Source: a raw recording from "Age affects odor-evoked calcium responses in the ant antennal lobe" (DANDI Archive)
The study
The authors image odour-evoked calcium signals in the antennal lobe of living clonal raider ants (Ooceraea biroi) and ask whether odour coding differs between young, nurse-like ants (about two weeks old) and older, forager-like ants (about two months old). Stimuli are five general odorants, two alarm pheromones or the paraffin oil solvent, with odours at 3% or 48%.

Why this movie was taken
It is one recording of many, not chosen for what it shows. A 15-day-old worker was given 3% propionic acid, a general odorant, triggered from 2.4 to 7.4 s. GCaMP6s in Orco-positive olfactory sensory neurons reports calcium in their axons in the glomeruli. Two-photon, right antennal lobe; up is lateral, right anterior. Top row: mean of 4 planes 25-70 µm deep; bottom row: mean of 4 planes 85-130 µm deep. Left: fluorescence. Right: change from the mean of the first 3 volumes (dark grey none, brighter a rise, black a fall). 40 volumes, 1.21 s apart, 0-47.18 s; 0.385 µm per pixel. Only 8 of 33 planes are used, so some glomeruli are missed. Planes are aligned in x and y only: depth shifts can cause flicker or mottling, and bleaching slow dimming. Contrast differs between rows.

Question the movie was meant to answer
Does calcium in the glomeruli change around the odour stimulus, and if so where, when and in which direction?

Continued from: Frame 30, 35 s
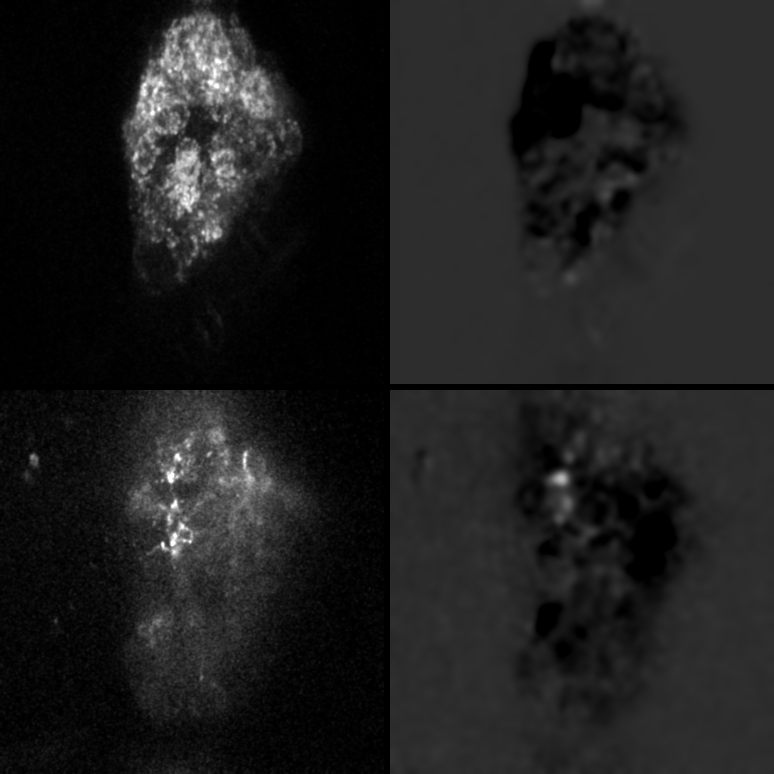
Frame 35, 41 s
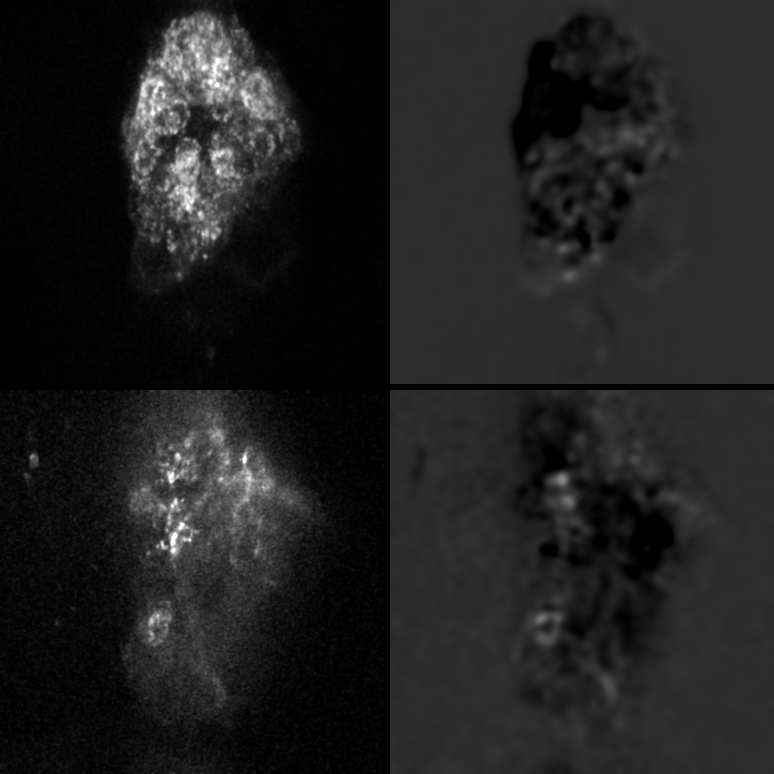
The deep antennal lobe is now shifting back and forth almost volume by volume, about 28 to 34 s after the odour command ended, and the signal still shows no response to propionic acid. The compact posterior-medial glomerulus climbs from below the reference at 35 s, brightens at 39 s, falls back at 40 s and returns at 41 s as a crisp ring. Repeated spontaneous bursts in its axons could raise calcium like this, but a thin fibre anterior-medial to it appears and fades in the same volumes, while the deep anterior loss widens at 40 s and shrinks at 41 s. Movement in depth is likelier, and the return shows that this glomerulus was displaced rather than silenced.

The stronger lateral spot also dims abruptly between 39 and 40 s and partly returns at 41 s, which favours a depth offset over slowly clearing calcium. Superficial posterior-lateral terminals, by contrast, stay near 70% of their starting signal while the rest of the lobe moves in and out. That steadiness fits bleaching or lasting lower resting calcium better than displacement; its confinement to one side could reflect uneven illumination or indicator level, but none of these is shown.

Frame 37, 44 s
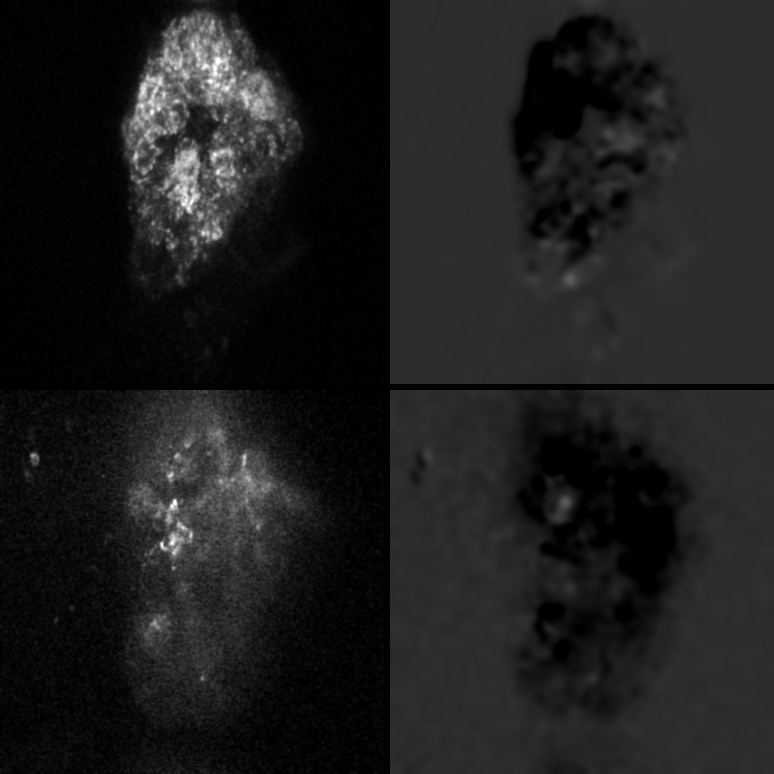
The deep antennal lobe shifts again about 35 to 36 s after the odour command ended, so these changes are unlikely to be a response to propionic acid. At 42 s the compact posterior-medial glomerulus is still a crisp ring with its neighbouring fibre, and the deep anterior loss shrinks. By 44 s that glomerulus has broken into a faint patch with parts below the reference, the fibre is gone, and the loss covers most of the deep lobe.

Widespread presynaptic inhibition could lower axonal calcium, but it would not remove fibres or redraw the isolated spot outside the lobe. Superficial glomeruli keep nearly the same layout, with only a slight merging of the elongated mass with its rounded neighbour. The layers are scanned one after another, so a brief movement while the deep planes were being scanned could explain a loss confined to them; bleaching would not be so abrupt.

In the deep lateral group, the lateral spot disappears by 42 s while its medial neighbour persists. Their independent swings could include some spontaneous calcium activity, but this movement hides it.

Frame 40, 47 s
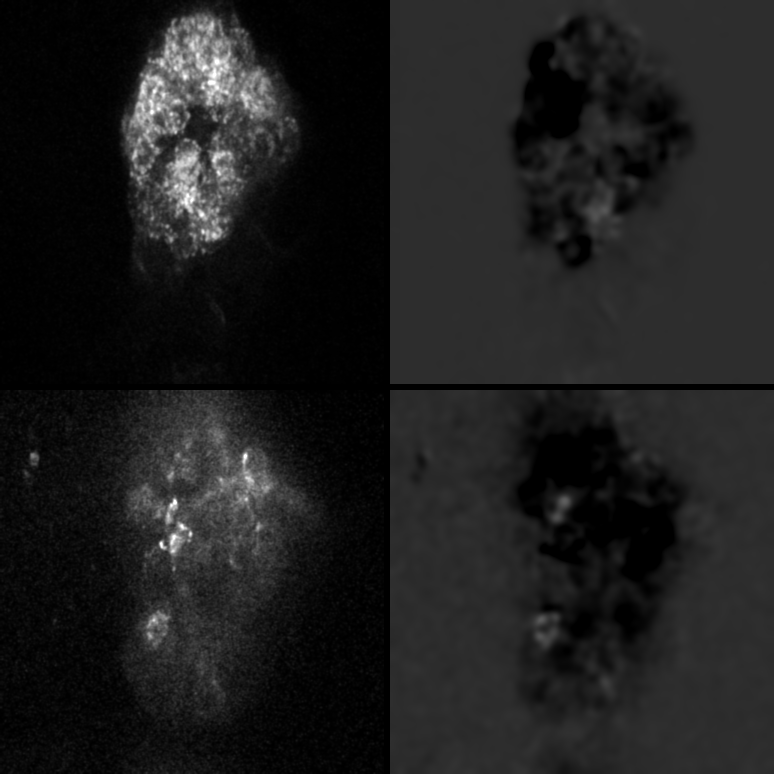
The deep antennal lobe partly regains its 41-42 s layout, about 37 to 40 s after the odour command ended, and the recording closes without a response assignable with confidence to propionic acid. The compact posterior-medial glomerulus reappears by 45 s and is a crisp ring again by 47 s, while a thin fibre returns beyond it and deep branching fibres sharpen. Spontaneous calcium entry into its axons could brighten it, but not redraw the fibres. Superficial glomeruli move elsewhere rather than back: their medial margin retracts at 45 to 46 s, a ring is uncovered there, and their layout differs more from 41-42 s than it did at 44 s. The anterior-medial superficial rise appears during this redrawing, so it too is probably displacement.

Superficial posterior-lateral terminals remain near 70% of their starting signal, which fits bleaching or lower resting calcium. Deep anterior and lateral terminals also remain low, probably from displacement with some bleaching, rather than sustained inhibition.

The lateral group's rise between 2 and 6 s remains the best candidate for sensory input: it was group-wide and no later volume repeats it. Movement explains part of it, so it is still unproven. Weak input, glomeruli outside these planes, or acid detection through Orco-independent receptors would all be missed here.

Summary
Orco-positive sensory neurons carry odour signals from the antenna into the glomeruli of the antennal lobe, where calcium entry into firing axons should brighten GCaMP6s. Before the trigger, axon terminals already outline packed glomeruli. Deep lateral and posterior-medial terminals brighten around 2 s. The posterior-medial rise soon ends, but the lateral group stays above the reference through 6 s, peaking at about 42% at 4 s and 45% at 6 s. Its puncta brighten in place across most of the group, then return to the reference by 7 s, quickly for calcium clearance alone. At 8 s, superficial terminals brighten on the anterior-medial side and fall elsewhere while glomerular outlines change. At 13 s, one lateral spot brightens as anterior terminals dim. The lobe then moves among several positions to the end, and the posterior-medial glomerulus returns as a ring at 47 s. Superficial posterior-lateral terminals fade to about 70% by 17 s and stay there. Tissue movement, probably in depth, best explains the abrupt changes; bleaching or lower resting calcium fits the steady loss better.

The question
This movie answers the question only partly. Signal changes in both directions, in superficial and deep glomeruli, but no change can be assigned securely to propionic acid. The deep lateral rise from 2 to 6 s is the best candidate: it falls largely within the command, covers most of the group, and never recurs on that scale; the 13 s event is mainly one spot. Superficial anatomy, used as a guide to depth, predicts roughly half of the rise, so movement contributes and the rest is only possible sensory input. A second 3% trial in the same ant shows no such rise, but its deep planes look different, so it does not settle the matter. The 8 s changes coincide with redrawn anatomy and do not demonstrate odour-off excitation or inhibition. A weak, unsampled or Orco-independent response remains possible, although in flies some Orco-positive neurons do respond to propionic acid (PMC9020824). One trial cannot establish an age effect.

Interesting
1. The lobe revisits recurring positions: superficial anatomy at 16 s closely matches 12 s, and the posterior-medial ring and a nearby deep fibre return together at 41-42 and 47 s. Muscle contraction or haemolymph pumping might move the brain. I am fairly confident of movement, but not its cause. Faster imaging with a calcium-insensitive marker, plus muscle and heartbeat recording, could test this.

2. Superficial posterior-lateral terminals lose about 30% within 17 s and then hold steady while the lobe moves. The same ant's second propionic acid trial shows a similar loss, whereas its 3-hexanone trial shows about half as much. Bleaching, a sustained fall in resting calcium, or a shared drift could do this. Confidence in any one is low. Solvent and odour-free recordings with a calcium-insensitive marker would separate them.

3. Many glomeruli appear as rings with darker cores. Sensory axons may be concentrated in the outer glomerulus, as in honeybees (PMC4148592), leaving the core to other neurons. I am moderately confident of the pattern, but optical sectioning could contribute. High-resolution fixed imaging with labelled sensory axons, projection neurons and synapses would test it.

